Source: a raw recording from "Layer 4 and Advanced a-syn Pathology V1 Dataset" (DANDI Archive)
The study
Alpha-synuclein preformed fibrils, which seed Lewy-like aggregates, were injected into mouse primary visual cortex (V1). Neuronal calcium was then imaged in vivo in layer 4 (Scnn1a-Cre:GCaMP8s mice, 3-6 months later) and at an advanced stage (Thy1-jRGECO1a mice, 11-13 months).

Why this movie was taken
It is one of many recordings, not chosen for its content; a spontaneous run (no visual stimulus listed) in live Thy1-jRGECO1a mouse 1127, 12 months after injection. The file does not say whether this mouse got fibrils or was a control. Two-photon imaging of jRGECO1a, a red calcium indicator in excitatory neurons, brighter when they fire; it does not label aggregates. Left: fluorescence, fixed contrast. Right: dF/F in the same field against each pixel's 30th percentile in this clip, 0% black to +48% white; fine speckle is noise, embossed edges are tissue motion. Raw frames 112-711 of 3000 at 10 Hz, 4 averaged per frame (0.4 s), 59.6 s in all. Frames were rigidly aligned and smoothed in space and time, so brief or tiny events are blunted. Bleaching is not corrected; scale and depth are not given.

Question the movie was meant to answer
What spontaneous calcium activity, if any, do excitatory neurons in this V1 field show, where and when?

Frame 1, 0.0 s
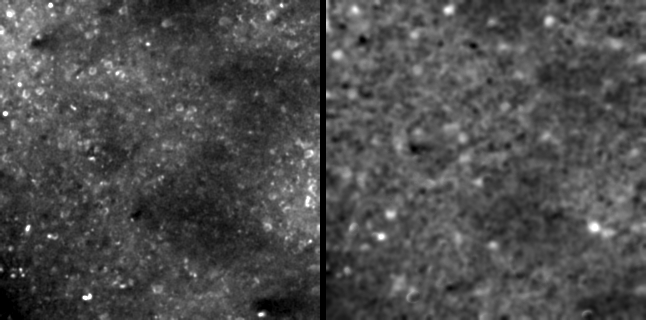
This field holds excitatory neurons of primary visual cortex packed among their dendrites and axons, with jRGECO1a reporting calcium in their cytoplasm. When a neuron spikes, voltage-gated channels admit calcium, the indicator brightens within tens of milliseconds, and the signal fades over a few hundred milliseconds or more as pumps and buffers clear it; in Thy1-jRGECO1a mice the half-decay after a visual response is 110-180 ms [PMC6181368]. Many somata appear as rings because the indicator carries a nuclear export signal. The hazy glow between them is probably unresolved neuropil, and the dark patches are probably shadows of overlying blood vessels. The smaller, very bright bodies may be indicator packed into lysosomes, which is documented in these lines [PMC6181368], or overfilled cells; they are not evidence of synuclein aggregates.

With no stimulus listed, the run asks what recurrent and internally driven input makes these cells fire a year after injection, in an animal whose treatment is unknown.

At this moment strong somatic activity looks sparse: a handful of soma-sized spots stand well above the rest, among them one in the lower right, a pair in the lower left and several along the upper edge. The neuropil is raised too, about 15% above baseline across the whole field. One frame cannot show whether that haze is shared calcium or indicator not yet bleached (jRGECO1a bleaches readily in thin axons [PMC4846379]), nor whether the bright cells are starting to fire or recovering.

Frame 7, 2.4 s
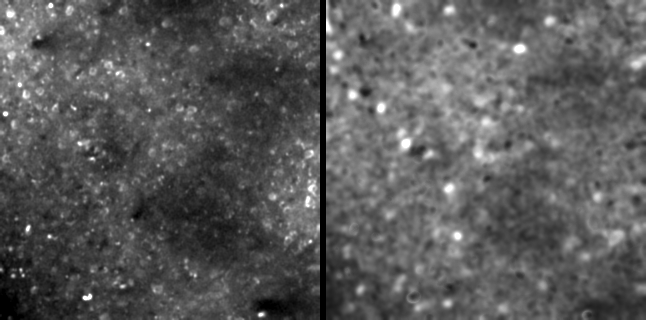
Individual excitatory neurons are firing in turn, so the active set is largely replaced within about two seconds. The strong lower-right cell was still climbing at the start; it stays high until 0.8 s, drops sharply by 1.2 s and is then gone, as expected when a short burst stops and calcium is cleared. One of the lower-left pair fades by about 1.2-1.6 s, while its neighbour lasts until about 1.6 s. A close pair in the upper middle rises and falls together around 0.8-1.6 s, perhaps sharing input.

Meanwhile a cell at the left rises by 0.8 s and stays elevated, suggesting repeated spikes. Others join from 1.6 to 2.4 s, including cells in the left half and one in the upper right. The one bordering a dark patch, probably a vessel, may be partly tissue movement.

Most somata stay quiet, but these late onsets are not independent: several cells peak together at 2.0-2.4 s as the neuropil brightens across the whole field. That points to a weak shared rise in input with a few cells firing on top of it, and no part of the field leads, so it does not look like a travelling wave.

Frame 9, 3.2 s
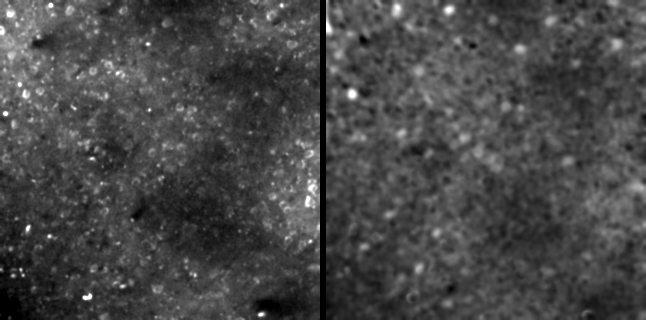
Several neurons that were active at 2.4 s stop firing almost together, and the surrounding neuropil quiets with them. Three cells in the left half and one lower down near the midline lose a third to a half of their jRGECO1a signal by 2.8 s and are near baseline by 3.2 s, consistent with calcium being cleared after brief bursts. The upper-right cell outlasts them, holding at 2.8 s before partly fading, so it probably fired slightly later or longer.

The haze dims across the whole field over the same 0.8 s, as the weak, shared rise in input passes. The compact bright bodies, whose light does not follow firing, keep their brightness above their surroundings, so neither blocked light nor a focus shift explains this well; falling neuropil calcium does.

Firing does not stop everywhere: the far-left cell stays high, one at the upper edge strengthens, and weaker signals appear in a cell near the upper-right corner and another low in the left half.

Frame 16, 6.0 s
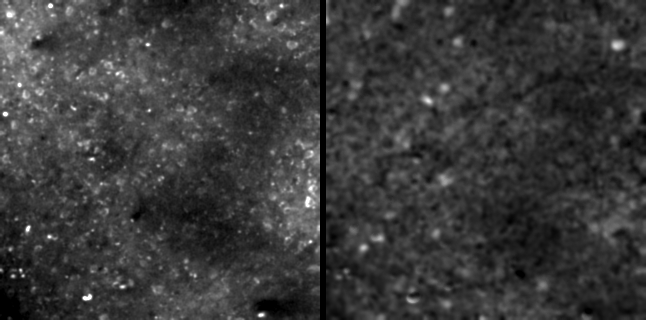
Firing passes to new excitatory neurons in both halves of the field, then ebbs as the neuropil quiets. By 3.6 s a right-edge cell, a central cell and two others brighten together; a further cell in the lower right is faint then and strong at 4.0 s. In the left half, cells at the upper-left edge fire through the same seconds, and active cells there are at least as numerous. The neuropil recovers slightly by 4.0 s across the field, suggesting input shared by both sides rather than a shift to one.

The right-edge cell is down by 4.8 s. The lower-right cell is weaker but lasts to about 5.6 s, alongside less bright neighbours. The central cell belongs to a closely spaced pair: it is active at 3.6-4.0 s, its partner at 4.8-5.2 s, so adjacent neurons are recruited separately.

The far-left cell ends its sustained run, falling to about half by 4.0 s and near baseline at 4.4 s, but it fires weakly again at 5.2-5.6 s. Haze and most somata fall by 6.0 s. Even so, the cell near the upper-right corner, quiet around 4-5 s, fires again from 5.6 s, and two neighbouring cells in the upper left join it, so sparse firing persists without the shared rise.

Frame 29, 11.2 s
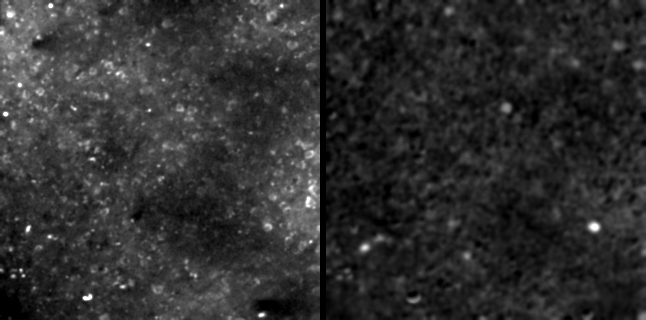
Firing passes through a changing set of excitatory neurons, and some of them fire again after a pause. The upper-left pair is quiet by 6.8 s, when a cell low in the left half begins a strong burst that peaks at 7.2 s. By 7.6 s a loose cluster in the lower right is active; one of its cells is still up at 8.8 s, near baseline at 9.6 s, then fires most strongly around 10.8 s, when its soma also brightens in the fluorescence. That makes two separate bursts likely. A lower-left cell, active at 6.0-6.8 s, likewise returns at 11.2 s.

A left-half cell is strong at 8.8 s, peaks near 9.2 s and is gone by 10.4 s. By then another cell farther left, faint at 9.6 s, has flared; it too is near baseline at 11.2 s. These cells do not form a consistent travelling sequence.

The neuropil brightens broadly at 8.8-9.2 s and is at its dimmest here by 11.2 s, probably a weak shared rise in input that passes. The left-half cell's burst, the strongest here, crests with that rise, whereas the lower-right cell's second burst peaks as the haze is ebbing. Strong firing in single cells can therefore ride on a shared rise but does not require it to be at its height.

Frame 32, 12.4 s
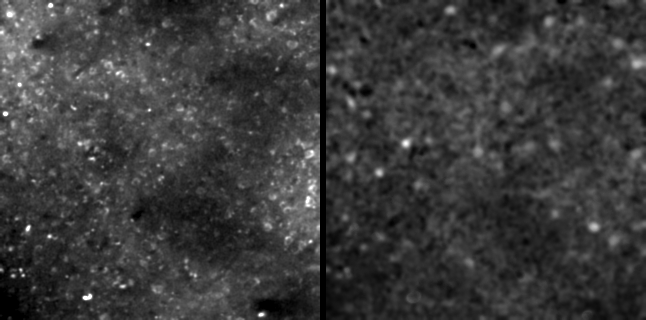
A weak, shared rise in excitatory activity builds again from the quiet state at 11.2 s, this time with somata and neuropil brightening together. The upper-right and right-edge cells lead at 11.6 s, while the haze is still low. By 12.0 s several more somata have joined, including two in the left half that strengthen further by 12.4 s. The neuropil has then brightened across much of the field, most clearly in its upper and central parts. This order suggests that a few cells fired before broader recurrent or long-range input arrived, but no wavefront is visible.

Cells active earlier follow their own courses. The lower-left cell holds to 11.6 s and then fades; the lower-right cell falls to about half by 11.6 s and then holds level to 12.4 s, perhaps through a few further spikes.

Dark embossed edges around the upper-left vessels and beside one of the left-half cells show that tissue moved, which may create some apparent onsets. The other left-half cell lacks such an edge and is a safer case of firing.

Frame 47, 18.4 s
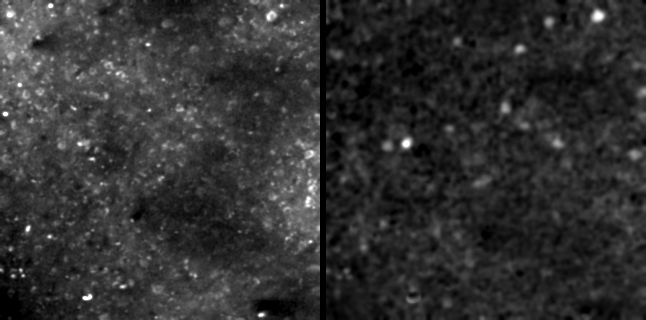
The shared rise that was building at 12.4 s becomes the largest climb from a trough so far, then drains away unevenly; the haze more than doubles from its low at 11.6 s, though it stays below the opening seconds. At 13.6 s the neuropil is bright over most of the field and cells fire in both halves, including two in the lower right. By 14.4 s one of that pair is silent and the right half's haze has dimmed, while a cluster of cells in the lower left and two at the upper-left edge are active. Locally biased recurrent input could sustain this left-sided phase, but with dark motion edges present and no moving front visible, I would not call it a wave.

Most of the cluster is quieter by 15.2 s. A smaller shared rise follows at 16.4-16.8 s, and the upper-right cell, active at 13.6 s, fires its strongest burst on it; two neighbouring left-half cells also fire then, one after the other. The neuropil is low by 17.6-18.4 s, yet the upper-right cell fires again at 18.4 s, so firing persists without the shared rise.

The left-half cell I distrusted for its motion edge peaks at 13.6 s, is gone by 16.4 s and flares again at 18.4 s as a compact soma, so it is probably truly firing.

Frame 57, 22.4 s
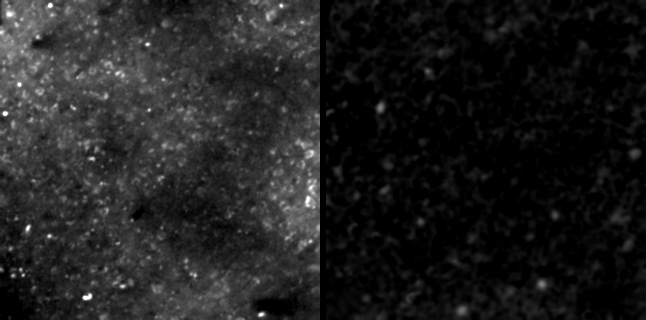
The excitatory network passes through a brief, moderate rise in shared activity, then falls into its quietest state so far. The upper-right cell is near baseline by 19.2 s, while the left-half cell fades more slowly and is gone by 20.4 s, so its last spikes probably came later. Different cells take over. One in the lower left is up at 19.2-19.6 s, another farther up peaks at 20.4 s, and one low in the right half appears at 19.6 s and weakens by 21.2 s. A cell near the lower right edge flares last, strongest at 21.6 s.

The neuropil, low at 19.2 s, is brighter by 20.4 s and collapses between 21.6 and 22.4 s together with that last cell. Tissue movement blurs cells around 21.2-21.6 s, so faint signals then are unsafe. The collapse itself leaves the compact bright bodies unchanged above their surroundings while the haze loses about 8%, which fits shared withdrawal of recurrent or long-range input better than a focus shift. A few weak somata remain at 22.4 s, so the silence is incomplete.

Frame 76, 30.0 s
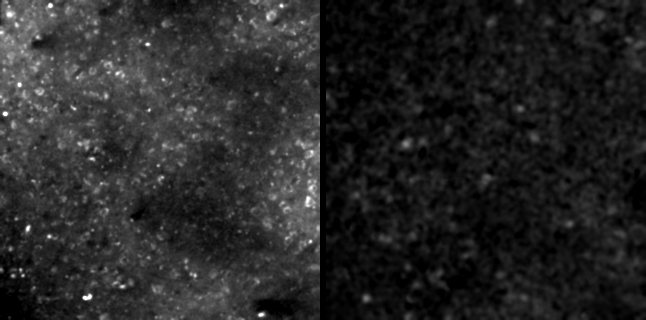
The network leaves its lull through small, changing sets of firing neurons, most prominently in the left half, with no burst on the scale of 13.6 s. One upper-left cell is active at 23.6 s and two others at 24.8 s. A lower-right cell is up from 23.6 to 26.4 s and gone by 27.6 s, in repeated or sustained firing.

The clearest evidence for independent recruitment is two neighbouring ringed cells in the left half. One is active at 24.8 and 26.4 s, at or below baseline at 27.6 s while its neighbour fires, then strongest at 28.8 s as the neighbour quiets. Each soma also brightens in the raw fluorescence, so these are probably separate bursts rather than motion. A cell nearer the midline likewise fires at 24.8 and 28.8 s, silent between.

The neuropil rises at 24.8 and 27.6 s and dips at 26.4 and 28.8 s; the brightest somatic signal falls in that second dip. By 30.0 s haze returns broadly but weakly and few somata are active, suggesting subthreshold shared input, or a slight focus change.

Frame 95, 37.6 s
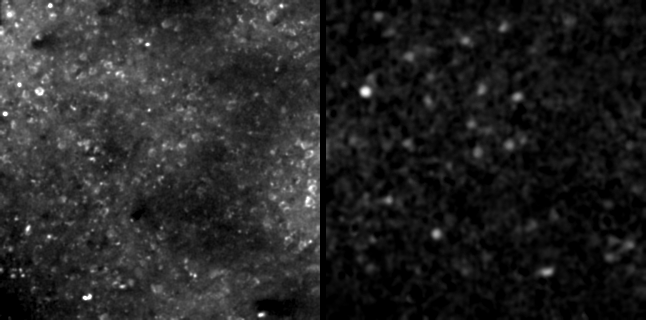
The network falls quiet again and then rebuilds, from isolated bursts to a scattered group of active excitatory neurons. A weak shared rise crests at 30.4 s with several cells in the lower field firing on it, and is gone by 31.2 s. One of them, a cell low in the left half, starts on that crest, peaks at 30.8-31.2 s and is silent by 32.4 s. Its firing outlasts the shared rise but began with it.

Weaker cells follow in the lower left. By 33.6-35.2 s activity favours the left half, where one cell's crescent-shaped signal may partly be tissue movement. At 36.4 s a right-edge cell joins, and an upper-middle cell that had been weakly active at 31.2 s fires more strongly.

An upper-left cell, the same one that fired at 24.8 and 28.8 s, bursts at 35.6-36.0 s, drops at 36.4-36.8 s and bursts again at 37.2-37.6 s, when it is the strongest cell and its soma brightens plainly in the fluorescence. The neuropil crests at 37.2 s and is already falling by 37.6 s, with about a dozen other cells weakly active, mainly in the upper and central field. Shared recurrent or long-range input probably recruits them, but no travelling front is visible.

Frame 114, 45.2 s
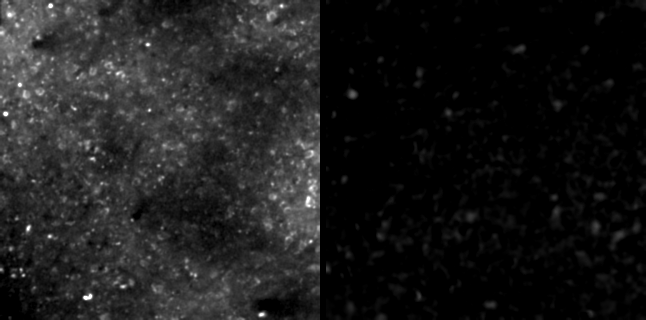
The shared rise collapses across the whole field by 38.0 s and breaks up into single-cell bursts; after a second, partial recovery the neuropil sinks again, to its lowest at 44.0 s. The upper-left neuron is still active at 38.8 s, down by 40.0 s, and fires strongly again at 42.8-43.2 s, its soma brightening in the fluorescence both times. A central cell, weakly active at 37.6 s, peaks near 39.2 s and has mostly faded by 40.0 s, probably after a short burst. A cell low in the right half fires at 38.8 s, and another near the upper edge peaks at 39.2-39.6 s, as the haze drops again.

From 40.4 to about 42 s sideways tissue movement smears the cells, so apparent onsets then are unsafe.

At 44.0 s nearly every part of the field lies below its baseline, even where no cells were active. The haze has lost about 8%, but the compact bright bodies keep their brightness above their surroundings and the tissue stays in register. Blood absorbing light would dim both, and a focus shift large enough to do this should blur or dim the bodies; a brief, shared lull in neuropil calcium fits better. The signal rebounds within about a second, too fast for bleaching.

By 45.2 s weak signals return, mostly in the lower right. The upper-left cell is quiet while its immediate left neighbour is modestly active, suggesting separate recruitment.

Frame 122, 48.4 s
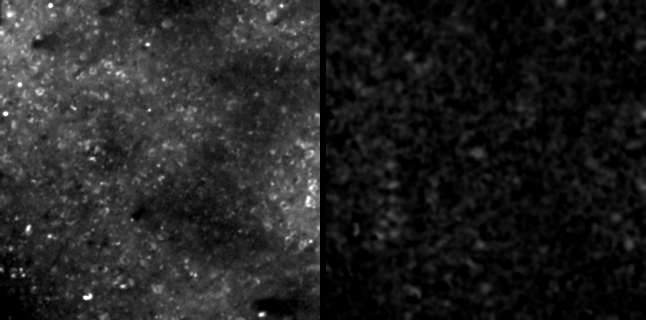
After the field-wide dip, the excitatory network resumes with a short relay of single-cell bursts. The left neighbour of the earlier upper-left cell is still active at 45.6 s, when the rest of the field is very quiet, and is gone by 46.4 s. By then another ringed cell in the upper left is firing; it peaks near 46.8 s and is near baseline by 48.0 s, a short burst followed by calcium clearance. A central cell is strongest at 46.4 s, fades, and returns weakly at 48.4 s. Low near the midline, one cell fades after 46.8 s as another nearby rises to a peak at 47.2 s, again showing that nearby cells are recruited separately.

Neuropil brightens modestly at 46.8 s, mainly in the upper field, and ebbs by 48.0 s. At 48.4 s it rises across nearly the whole field with few strong somata. The compact bright bodies do not brighten with it, so weak shared input that has not yet driven many cells to spike is a better reading than a focus or blood-volume change.

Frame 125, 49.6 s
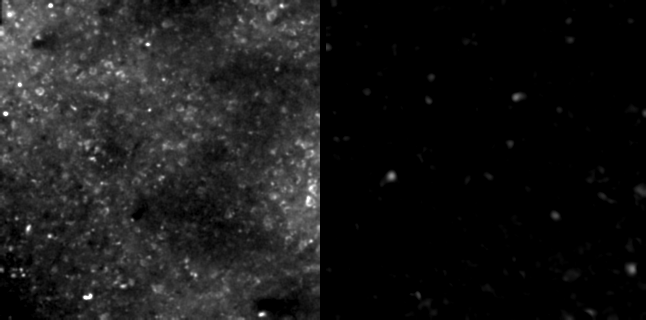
A small set of excitatory neurons fires in a quick relay on a shared rise that then collapses. The central cell, weakly active at 48.4 s, peaks at 48.8 s and is nearly gone by 49.2 s, even though other cells are still brightening then. An upper-left cell and one at the lower-right edge are also up at 48.8 s. An upper-middle cell and a left-half cell begin to rise then and are strongest at 49.2 s, with two upper-left cells joining weakly. At the lower-right edge the first cell fades and its neighbour is the brighter by 49.6 s, again showing separate recruitment.

The neuropil peaks at 48.8 s, then nearly the whole field drops below baseline at 49.6 s, as at 44.0 s. The crest comes just before most of these somata peak, as expected if shared input drives them. The drop again spares the compact bright bodies, so it reads as a shared fall in neuropil calcium, not as blocked light or lost focus. The cells still above baseline at 49.6 s stand out against that quiet background and were probably firing within the last second.

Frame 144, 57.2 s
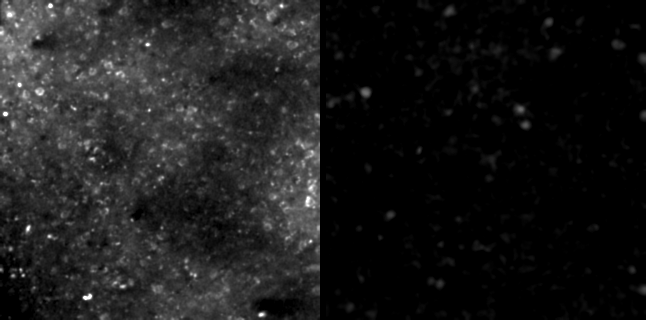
The network rebuilds into a moderate, regionally biased rise, is cut off by a third field-wide drop, and then resumes as sparse, persistent firing. A neuron at the left edge fires first and most strongly, at 50.0-50.4 s, while most of the field is still dark, and a few others in the lower half follow by 50.8 s. The neuropil is then raised mainly in the lower field. By 52.0 s several somata stand out, including a right-edge cell, an upper-left cell and others in the lower right, where the haze is highest. This bias fits local recurrent input better than a uniform change in light or focus would, though a tilt of the tissue could mimic it.

At 53.6 s almost every soma and the haze are below baseline. As at 44.0 and 49.6 s, the compact bright bodies hold steady, so this is probably another shared lull in neuropil calcium.

At 54.4-54.8 s an upper-right cell flares. Just right of centre, one neuron stays active from about 54 to 57.2 s, first beside a weak left neighbour, then together with another just above it, probably through repeated spiking. The left-edge neuron fires again at 54.8-56.0 s. The upper-left cell seen at 52.0 s bursts once more at 56.4-56.8 s and is fading at 57.2 s, when several weaker cells are active in the upper field but the haze stays faint.

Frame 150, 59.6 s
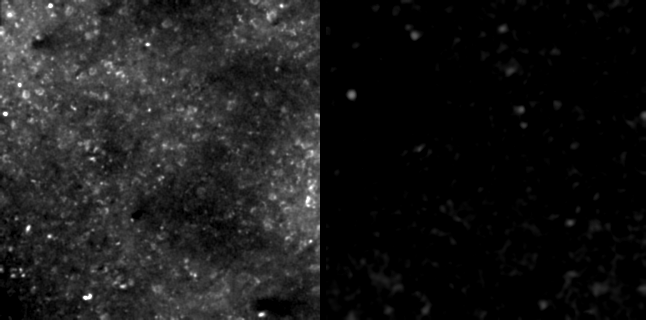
The network drops into another field-wide low, then restarts with different neurons, including neighbours of cells that had just fired. The upper-left cell is nearly back to baseline by 57.6 s, while haze and somata elsewhere fade by 58.0 s. This low is shallower than the one at 53.6 s and again spares the compact bright bodies, which favours a shared lull in neuropil calcium. A cell left of the midline brightens weakly at 58.4-58.8 s and is gone by 59.2 s, a brief burst.

Just right of centre, the lower cell of the close pair returns at 58.8-59.2 s and weakens by 59.6 s as its upper partner reappears. The two were active together at 57.2 s, so they overlap at some moments and take turns at others. The left neighbour of the earlier upper-left cell rises from 58.8 s and is strongest at 59.6 s, its soma brightening in the fluorescence too. Haze returns mainly in the lower field, yet the strongest somata are in the upper half.

Overall, this clip shows sparse, rotating, recurring single-cell bursts, more frequent during weak shared rises of the neuropil, with no clear wave; it cannot tie them to synuclein pathology.

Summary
Excitatory V1 neurons receive recurrent and long-range input even without a stimulus. When they spike, calcium enters and jRGECO1a brightens, then fades as calcium is cleared. Here a small, changing set of cells fired against a mostly quiet population, in transients typically about 1.3 s wide after the movie's smoothing. Many fired again: the lower-right cell bright at 0.0-0.8 s was gone by 1.6 s and burst again near 4.0, 8.0 and 10.8 s, and one upper-left cell burst about every 4-8 s, including 24.4, 28.8, 35.6, 37.6, 43.2 and 56.8 s.

Weak rises of the neuropil, in step across the field, came repeatedly, including 2.4, 9.2, 13.6, 16.8, 30.4, 37.2 and 48.8 s, and somatic bursts clustered on them. The 13.6 s rise had a late phase favouring the lower left at 14.4 s. Between rises the haze fell by roughly 4-8%, most deeply near 22.4, 38.0, 44.0 and 53.6 s, and different cells then restarted firing. Tissue movement smeared the picture at about 40.4-42 s.

The haze was about 19% lower in the last five seconds than in the first, while compact bright bodies lost only about 2%, so the light itself did not fade. Bleaching in thin processes, where jRGECO1a bleaches most [PMC4846379], or less neuropil calcium could explain that. Somatic transients became rarer mainly in the last ten seconds, too short a span to call waning activity.

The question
The movie answers this partly. It clearly shows spontaneous, sparse bursts scattered across the field, with the active set changing within seconds (0.0-3.2 s) and many cells recurring. Timing is neither fully asynchronous nor tightly synchronous: more cells peak when the neuropil is raised than chance shifts of the same traces give, yet some strong bursts occur as it ebbs (10.8 s) or is low (43.2 and 50.4 s). Parts of the field rise and fall together within 0.4 s, and no travelling wave was visible. In other V1 recordings neuropil is likewise coherent over at least 200 µm and reflects many axons and dendrites [PMC5519560].

Faint cells remain uncertain because of motion and noise, and the slow decline because bleaching is uncorrected. Smoothing hides single spikes and exact order. With treatment unknown and aggregates unlabelled, the clip cannot show whether synuclein pathology altered this activity.

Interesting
1. Adjacent neurons are often active at different times, but not as strict alternation. The upper-left pair takes turns (24.8-28.8 s, 42.8-45.6 s), no more than chance could give over one minute; the pair right of centre takes turns at 58.8-59.6 s yet tends to be active together over the whole clip. Partly shared input with separate spike thresholds, or local inhibition, could do this. I am fairly confident of the timing, not of the cause. Longer neuropil-corrected recordings with shuffled controls would test it, and silencing interneurons would test inhibition.

2. Field-wide lows of the haze recur throughout, about 3-8 s apart. At 44.0, 49.6, 53.6 and 58.0 s the compact bright bodies keep their brightness above their surroundings while the haze drops 4-8%, which argues against absorbed light, lost focus or bleaching and for shared lulls in neuropil calcium, perhaps slow cortical or arousal-linked fluctuations. A spontaneous run in another mouse of this dataset shows lows of similar depth and spacing. Confidence is moderate, because blood-volume artefacts do occur in two-photon imaging [PMC12119086] and no calcium-insensitive marker was recorded. Such a marker, with pupil and electrical recording, would settle it.

3. Several very bright compact bodies persist throughout without soma-like transients; one near the lower left shows only a motion-like crescent (0.0 and 11.2 s). They may be lysosomal indicator deposits, which co-localise with LAMP-1 in V1 [PMC4846379], or unhealthy, overfilled cells. Confidence is low, partly because display saturation hides changes in the brightest. Unsaturated imaging and LAMP1 and phospho-synuclein staining of the same tissue could identify them.

